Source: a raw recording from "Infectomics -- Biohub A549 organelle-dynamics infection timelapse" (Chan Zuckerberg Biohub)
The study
The archive films live A549 human lung adenocarcinoma cells carrying fluorescent reporters, in 3D over time on Mantis, a correlative label-free and light-sheet microscope. Three conditions were filmed with this marker, 81 fields each: uninfected, dengue virus (MOI 5) and Zika virus (MOI 5).

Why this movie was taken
It is one of many fields of the uninfected control (no virus or vehicle added), for comparison with the infected wells. It was not chosen for any event and may be uneventful. Left panel: fluorescence, green = CAAX-mScarlet (plasma membrane), magenta = H2B-IFP (nucleus). Right panel: label-free phase of the same field, a single plane. 0.260 µm per pixel; 11 frames, 120 min apart, from about 5 h to 25 h after the other wells were infected (taking the archive's 'hours post perturbation' as the first frame). Fluorescence is a projection that may not span the cells' whole depth, shown with gamma 0.7 and fixed contrast; the brightest parts can saturate. Bleaching, drift and focus are not corrected. Fields of one well can overlap, so they are not independent replicates.

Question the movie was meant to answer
Without virus, what do the cells' membranes, nuclei, shape, position and number do over about 20 h, if anything, as a baseline for the infected wells?

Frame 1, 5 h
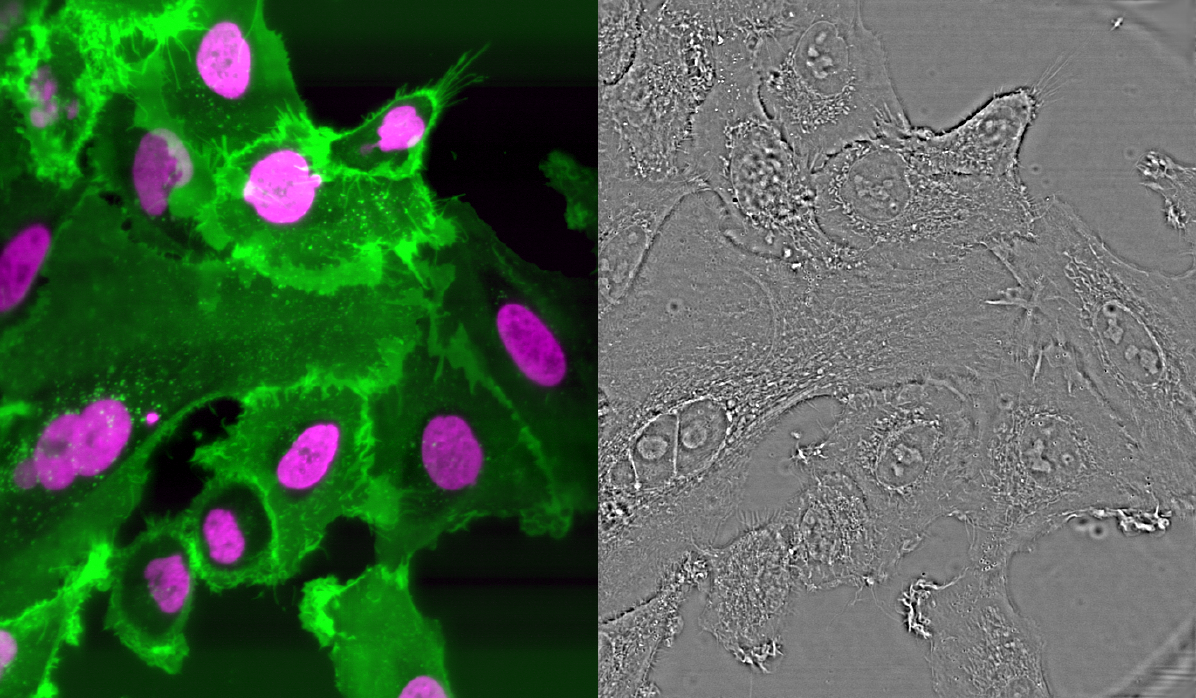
These A549 cells are lung adenocarcinoma cells of alveolar epithelial origin, growing as a loose, incomplete sheet. CAAX-mScarlet is lipid-anchored to the inner face of the plasma membrane, so it reports cell edges, ruffles and protrusions. H2B-IFP sits in chromatin and reports nuclear shape, division and death. A549 cells normally spread, crawl by actin-driven protrusion and divide roughly once a day (doubling time 22 h in one study, PMC1368995). With no virus added, this field tests how much change in shape, position and number the cells make by themselves.

At 5 h most cells are well spread and in interphase: their nuclei are smooth ovals with nucleoli visible in phase, and none shows condensed mitotic chromosomes. Open gaps leave room to migrate. Membrane is concentrated in ruffled margins and fine spikes, and the small upper cell bears long fibres on its free side, either filopodia or retraction fibres left as it moved. CAAX puncta are probably endocytic vesicles.

The population is already uneven without infection. A very large, flat cell appears to hold at least two nuclei pressed together, with a small H2B body nearby that is probably a micronucleus, suggesting earlier failed division. Two upper cells have lobed or budded nuclei. One at the upper left has dim, patchy H2B, either from damage or because a thick cell holds part of its nucleus outside the projection. A cell beside the budded one is already compact and granular, so it may be loosening its grip.

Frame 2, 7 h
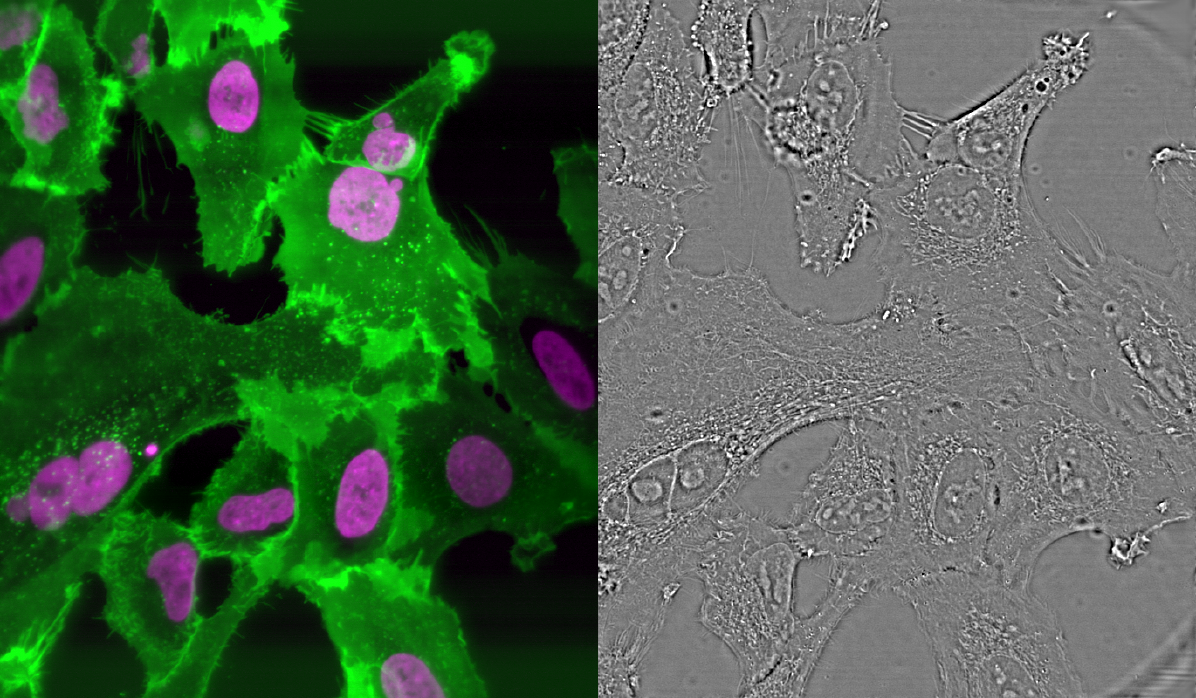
The cells are rearranging by crawling, and no nucleus shows mitotic chromosomes. In the upper group, contacts have come apart and opened a gap beside the large flat cell, where thin CAAX strands on the bare surface are probably retraction fibres from departing cells. A neighbour has pushed a broad lobe into the space. The cell with the large budded nucleus has shifted sideways by roughly 22 µm and spread, probably by actin-driven protrusion, and its nuclear bud remains.

The small upper cell has stretched out a ruffled tip where its fibres were, so those were more likely filopodia than retraction fibres. In the lower group, cells slide and spread, and some nuclei elongate with them.

The granular cell beside the budded one has probably rounded up. Its oval nucleus is gone from the projection, and a compact granular body with only a speck of H2B sits about 15 µm away. Rounding can lift chromatin out of a shallow projection, so loss of H2B does not by itself mean death: detachment, mitosis and death all remain open. The multinucleate cell persists, its micronucleus moving with its nuclei.

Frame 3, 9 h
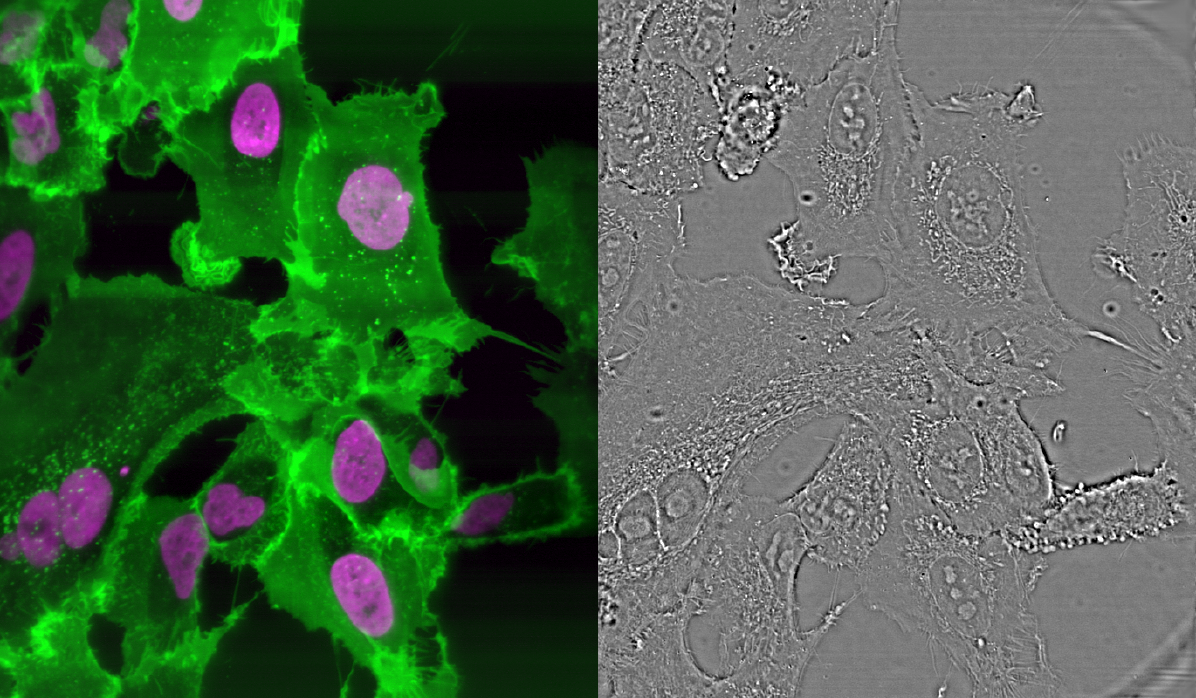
A dim-nucleus cell at the lower right has probably divided between frames. At 7 h it was broad, with one oval nucleus of about 255 µm². Now that nucleus is gone and two compact, thick-edged cells sit in its place, with small nuclei of about 86 and 107 µm², similarly dim and 20 µm apart. Small paired nuclei in cells still rounded up are what fresh daughters look like before they respread. Mitosis itself was not caught, but the only other dim-nucleus neighbour belongs to the separate cell whose lamella remains across the gap at the right.

Elsewhere cells crawl and break contacts. Gaps change place more than they grow, since the open area is about the same as at 5 to 7 h. The small upper cell with the lobed nucleus is no longer in view. It probably crawled out of the field behind its ruffled tip, though detachment is possible. The large cell with the budded nucleus has taken over that space, its bud still attached, so the defect is stable. The gap to its right is still tethered by long, taut CAAX strands, probably retraction fibres left as the dividing cell and its neighbour pulled in.

The neighbour to its left ends in a tightly folded CAAX ruffle, probably a lamella that failed to stay attached and curled back. The granular rounded body persists with a mere speck of H2B but a CAAX outline, so it may still be a living cell.

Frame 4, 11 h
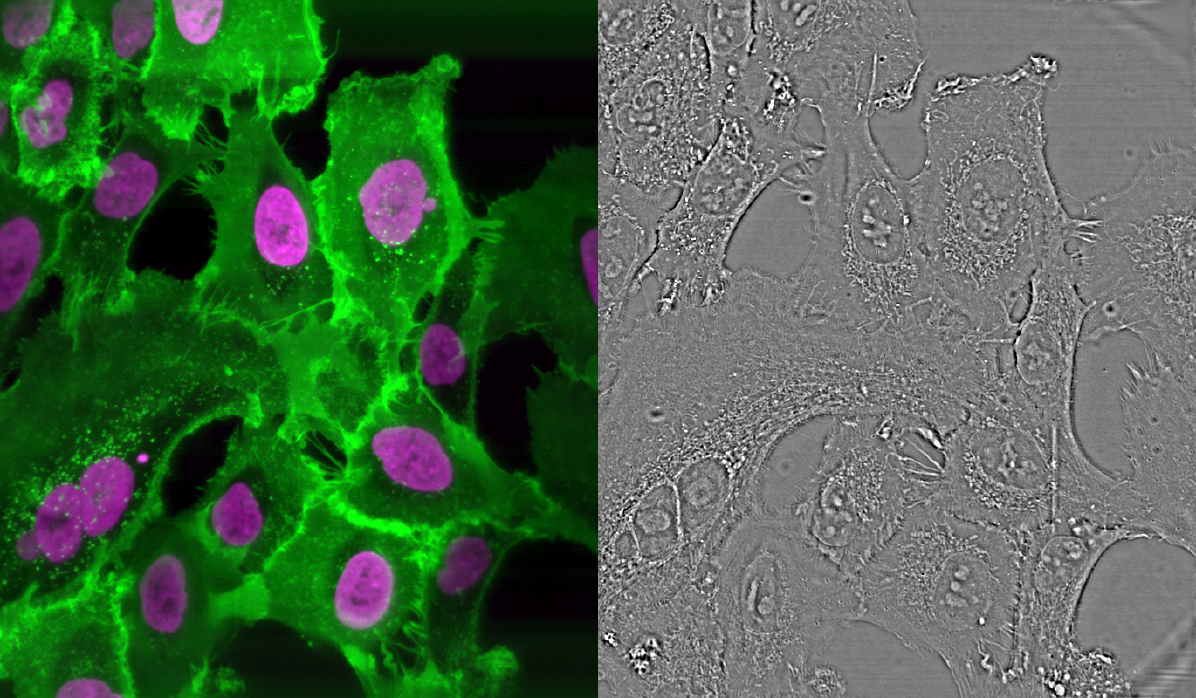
The sheet is closing up again as cells crawl and respread, and no nucleus shows mitotic chromosomes. The cell that carried the folded ruffle has moved its nucleus roughly 28 µm toward the large flat cell, leaving a narrow tail. The ruffle is gone, probably resorbed or spread back into lamella. The right-hand neighbour has spread into the wide gap and now meets the budded cell through short spikes. The nuclear bud persists and stands out more clearly.

The two probable daughters have parted to about 55 µm, one squeezing upward between neighbours and the other downward, and both have flattened. Their dim nuclei have grown to about 167 and 152 µm², half again or more, as expected when chromatin decondenses and cells respread in early G1.

The granular rounded cell has most likely come back down. A spread cell now lies about 19 µm from its former position, with one whole nucleus about the size of the one lost from view after 5 h, and no other nucleus nearby could have supplied it. That argues against death, and a single nucleus argues against mitosis. Interphase cells can round up when they partly lose adhesion and respread later (PMC10165398), which fits here.

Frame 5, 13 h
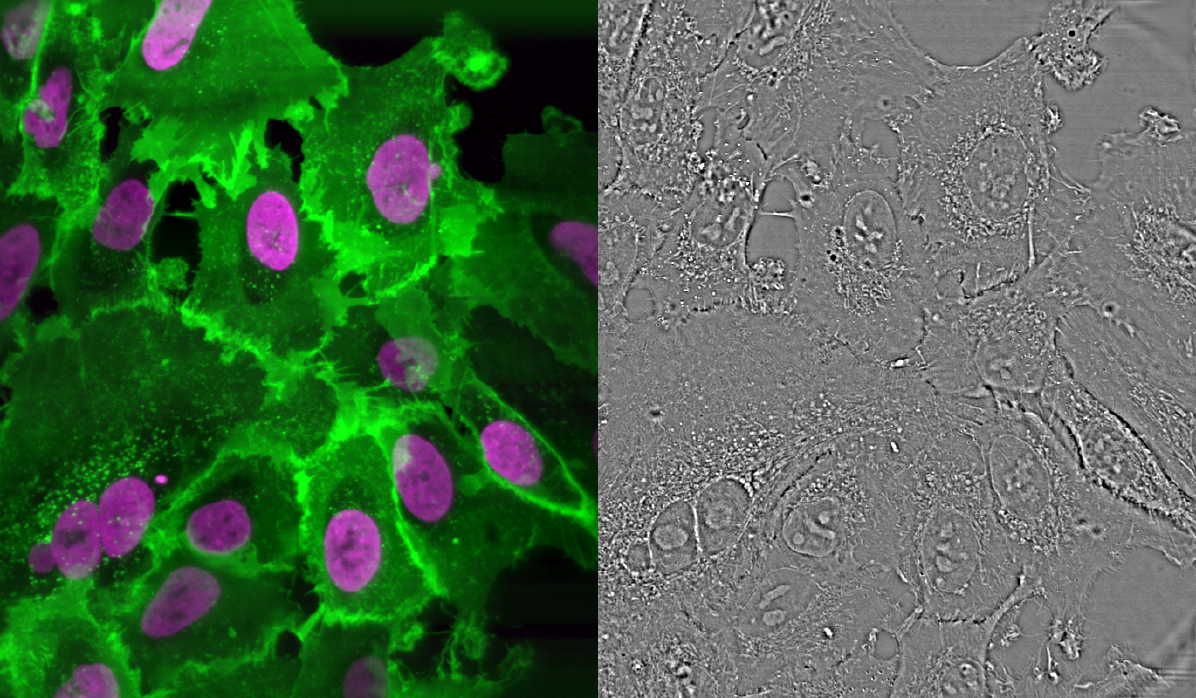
The cells are still crawling, and lamellae have now closed most of the gaps, roughly halving the bare area since 11 h; no nucleus shows mitotic chromosomes. The upper cell has spread across to the budded cell, and membranes also cover much of the gap beside the large flat cell and the wide one on the right. Toothed CAAX margins and folded ruffles at the new borders fit active protrusion rather than settled junctions.

Neighbours are probably overlapping: a sharp CAAX boundary crosses the nucleus of the daughter that moved upward, as if another lamella lies above or below it. A projection cannot say which.

A narrow, thick-edged cell now lies at the right. It probably crawled in from outside the field. It is unlikely to be the lower daughter, because its nucleus carries about four times as much H2B signal as that daughter's did; a dim nucleus at the lower edge is a better match.

The nuclear bud and micronucleus persist, and the multinucleate cell also holds a third, smaller nuclear body.

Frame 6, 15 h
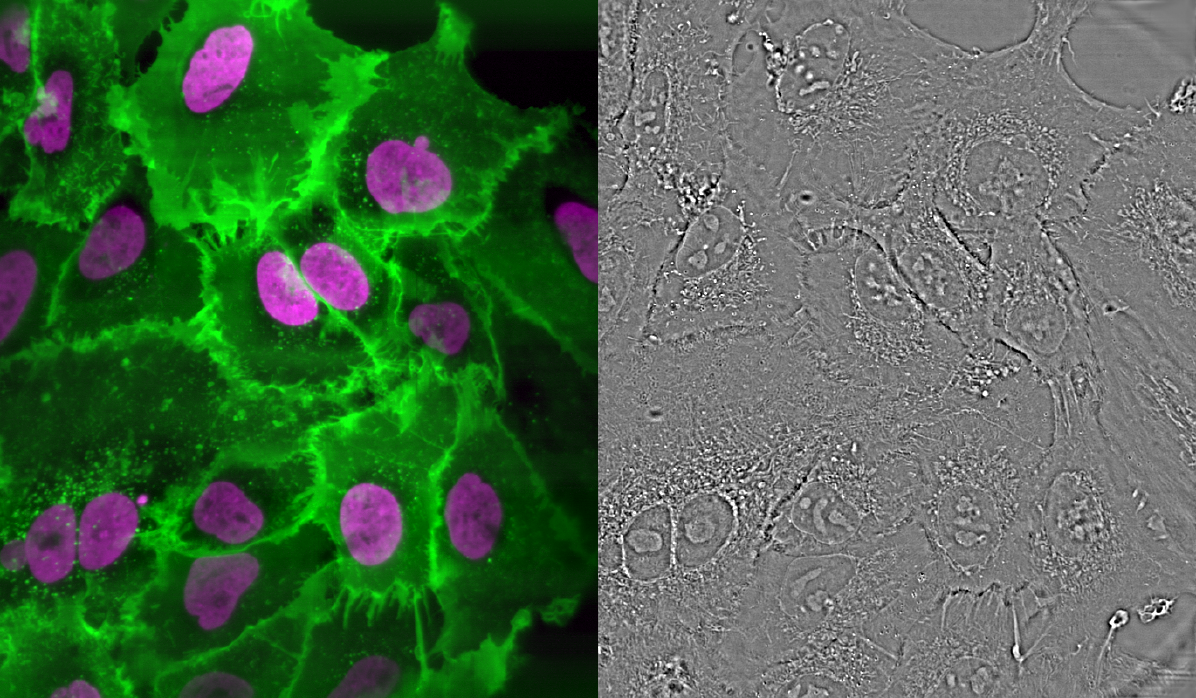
The cells continue to crawl into one another's space, and the sheet has become nearly continuous. The bright oval nucleus below the upper cell now has a close neighbour, with a CAAX-lined border between them. The pair looks like daughters of a division, but each nucleus is about as large and H2B-bright as the single one was, whereas new daughters should be smaller and share its chromatin. More likely the narrow, thick-edged cell squeezed in: its nucleus is missing from the right, and a similar thick-edged outline now flanks the pair. That would mean roughly 65 µm in 2 h, which is fast, and its nucleus would also have to read about 45% brighter than before; a 2 h gap cannot prove it.

The upper daughter, with the dim nucleus, has shifted aside and its nucleus is indented, perhaps from crowding. The budded nucleus has apparently rotated, carrying its bud from its side to its top, as crawling cells' cytoskeletons can do. Below, parallel CAAX fibres trail from a cell whose nucleus moved upward, probably retraction fibres. The multinucleate cell keeps its micronucleus, and no mitotic chromosomes are visible.

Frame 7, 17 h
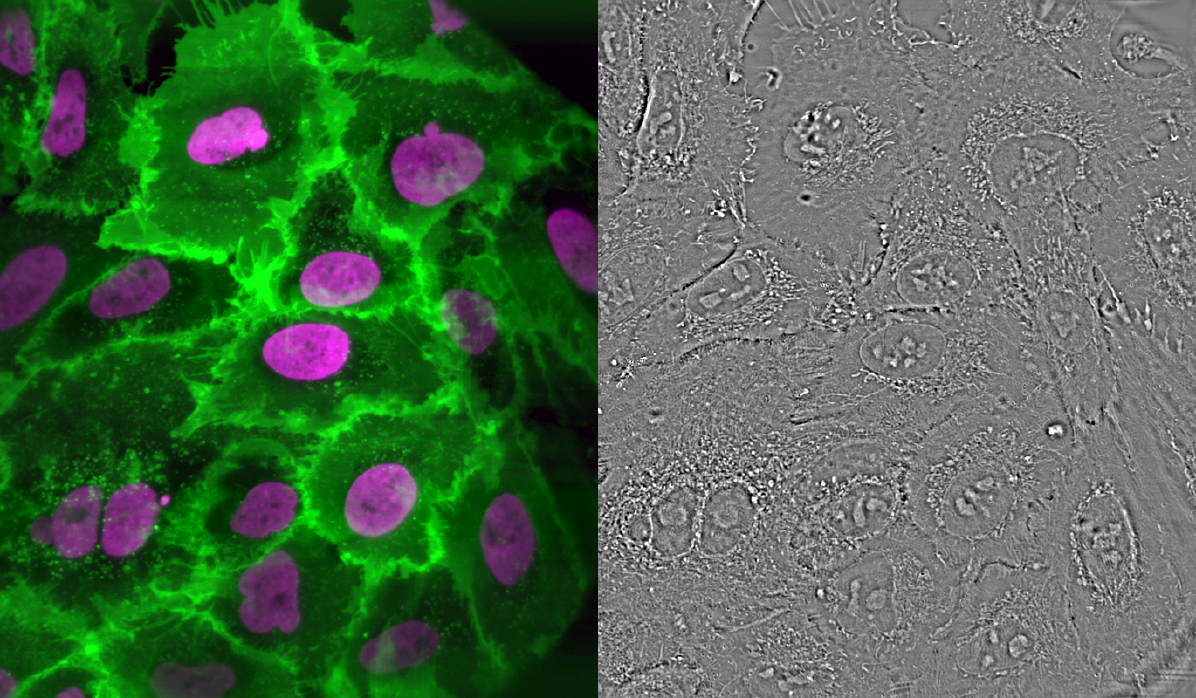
The sheet is tightening into a nearly continuous, more polygonal layer as the cells keep crawling. The close pair has spread apart: the brighter nucleus has moved away, leaving their centres about 20 µm apart rather than 14, and both nuclei have turned lengthwise along a toothed CAAX border. Both remain large and H2B-bright, which still favours neighbours in interphase over recent daughters, though their origin is unproven.

The large upper cell's nucleus has turned, and its crease has given way to a lobed outline with a small, bright H2B bud. This could be a new bleb or an old lobe brought into view. The other budded nucleus keeps its bud.

CAAX now overlies part of the dim nucleus, so a neighbour's lamella probably overlaps that cell. Below, the parallel fibres are gone, probably retracted or covered by a respreading neighbour, and one nucleus has become deeply notched, perhaps from squeezing. Another nucleus enters at the top edge, so the higher count need not mean division; no mitotic chromosomes are visible.

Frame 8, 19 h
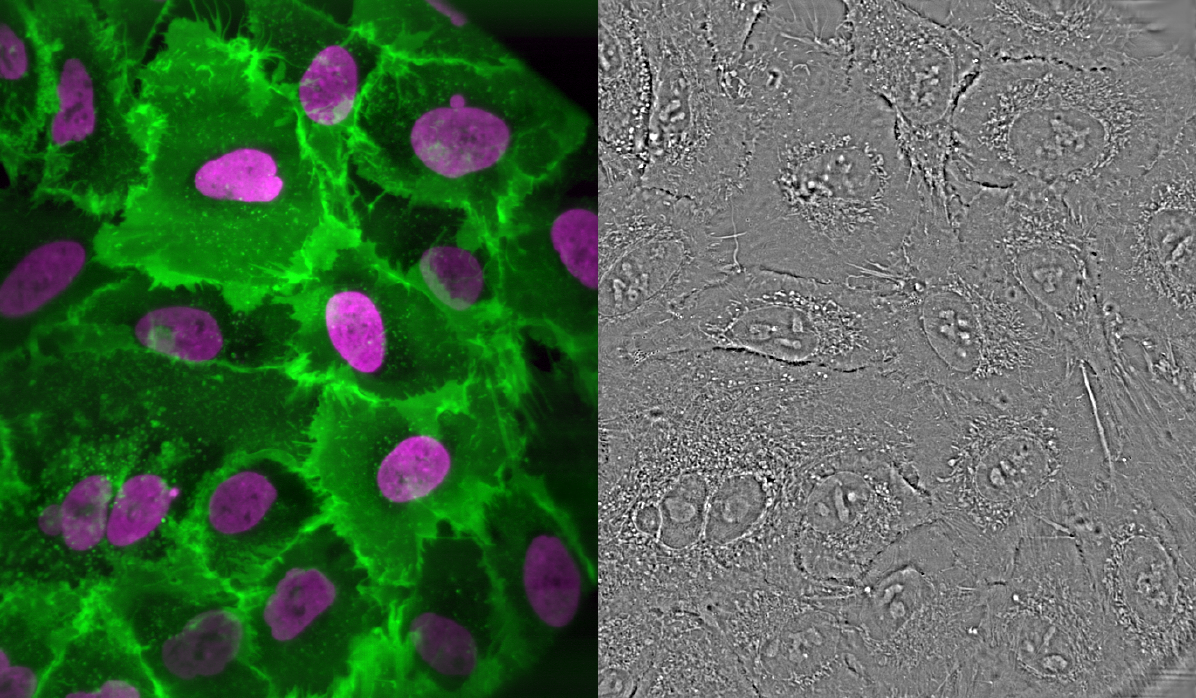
The cells have nearly filled the space, yet they still crawl past one another rather than locking into a static epithelium. The close pair has separated: the brighter nucleus has turned upright and shifted about 14 µm, while its partner has left. That partner is probably the nucleus now wedged between the large upper cell and the budded cell, roughly 50 µm away. It sits in a narrow, thick-edged cell whose tapered tail points back the way it would have come. This fits the earlier idea of one fast cell squeezing through its neighbours, although its H2B reads about a quarter dimmer and entry from the top edge is possible.

The upper cell's bright H2B bud now looks like one side of a cleft nucleus, so an old lobe seen from a new angle is more likely than a new bleb. The deeply notched lower nucleus has become nearly oval, suggesting reversible squeezing. CAAX edges still cross the dim nucleus, consistent with overlapping lamellae. The budded and multinucleate cells keep their defects, and no mitotic chromosomes are visible.

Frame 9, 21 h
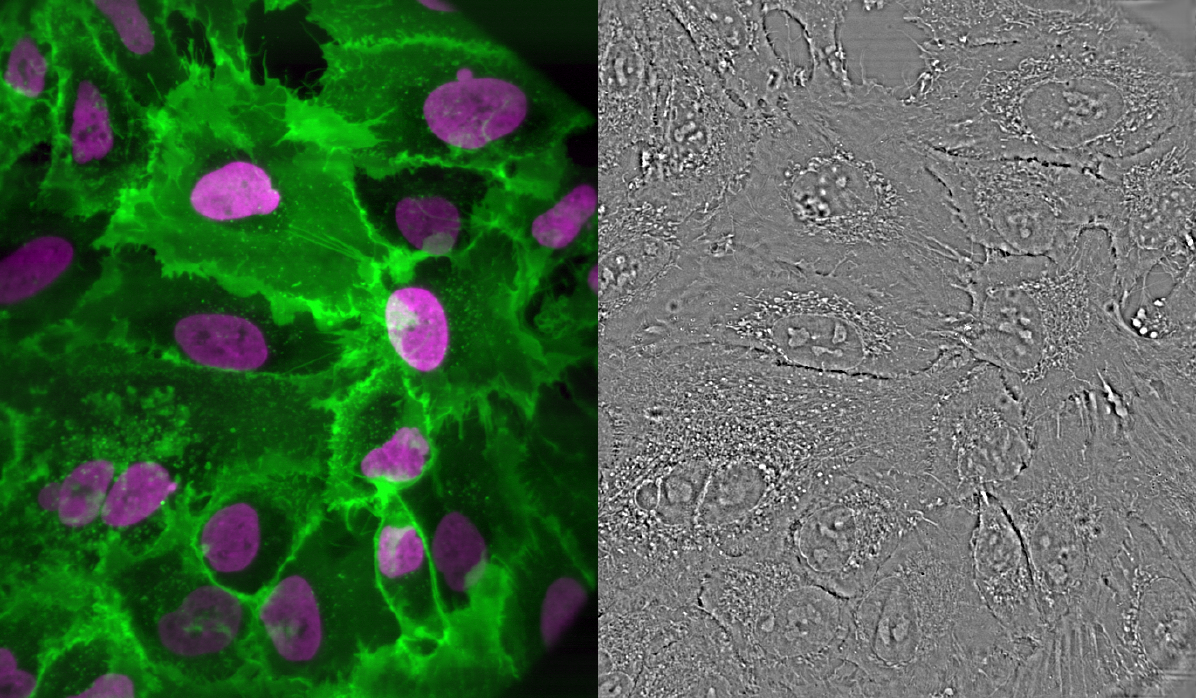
A cell in the lower half has probably divided, the second division in this field after the dim-nucleus cell at 7 to 9 h. At 19 h a broad cell held one large, H2B-bright oval nucleus of about 279 µm²; now two smaller, similarly bright nuclei of about 201 and 158 µm² lie about 24 µm apart at its place, and their summed H2B signal is within a fifth of the original's. The upper is lobed, as early G1 nuclei often are while re-expanding. Their cells taper to an intense CAAX knot, probably the late cytokinetic bridge or membrane folded around it. Mitosis itself fell between frames, which is plausible because it usually takes about an hour. A second cell squeezing in is less likely, since no neighbour with a matching nucleus was close.

Elsewhere the cells keep crawling. The wedged cell has left its slot, perhaps through the top edge, and a gap has opened there. The bright oval nucleus has moved about 16 µm away from the upper cell, leaving space beside the daughters. The budded and multinucleate cells persist.

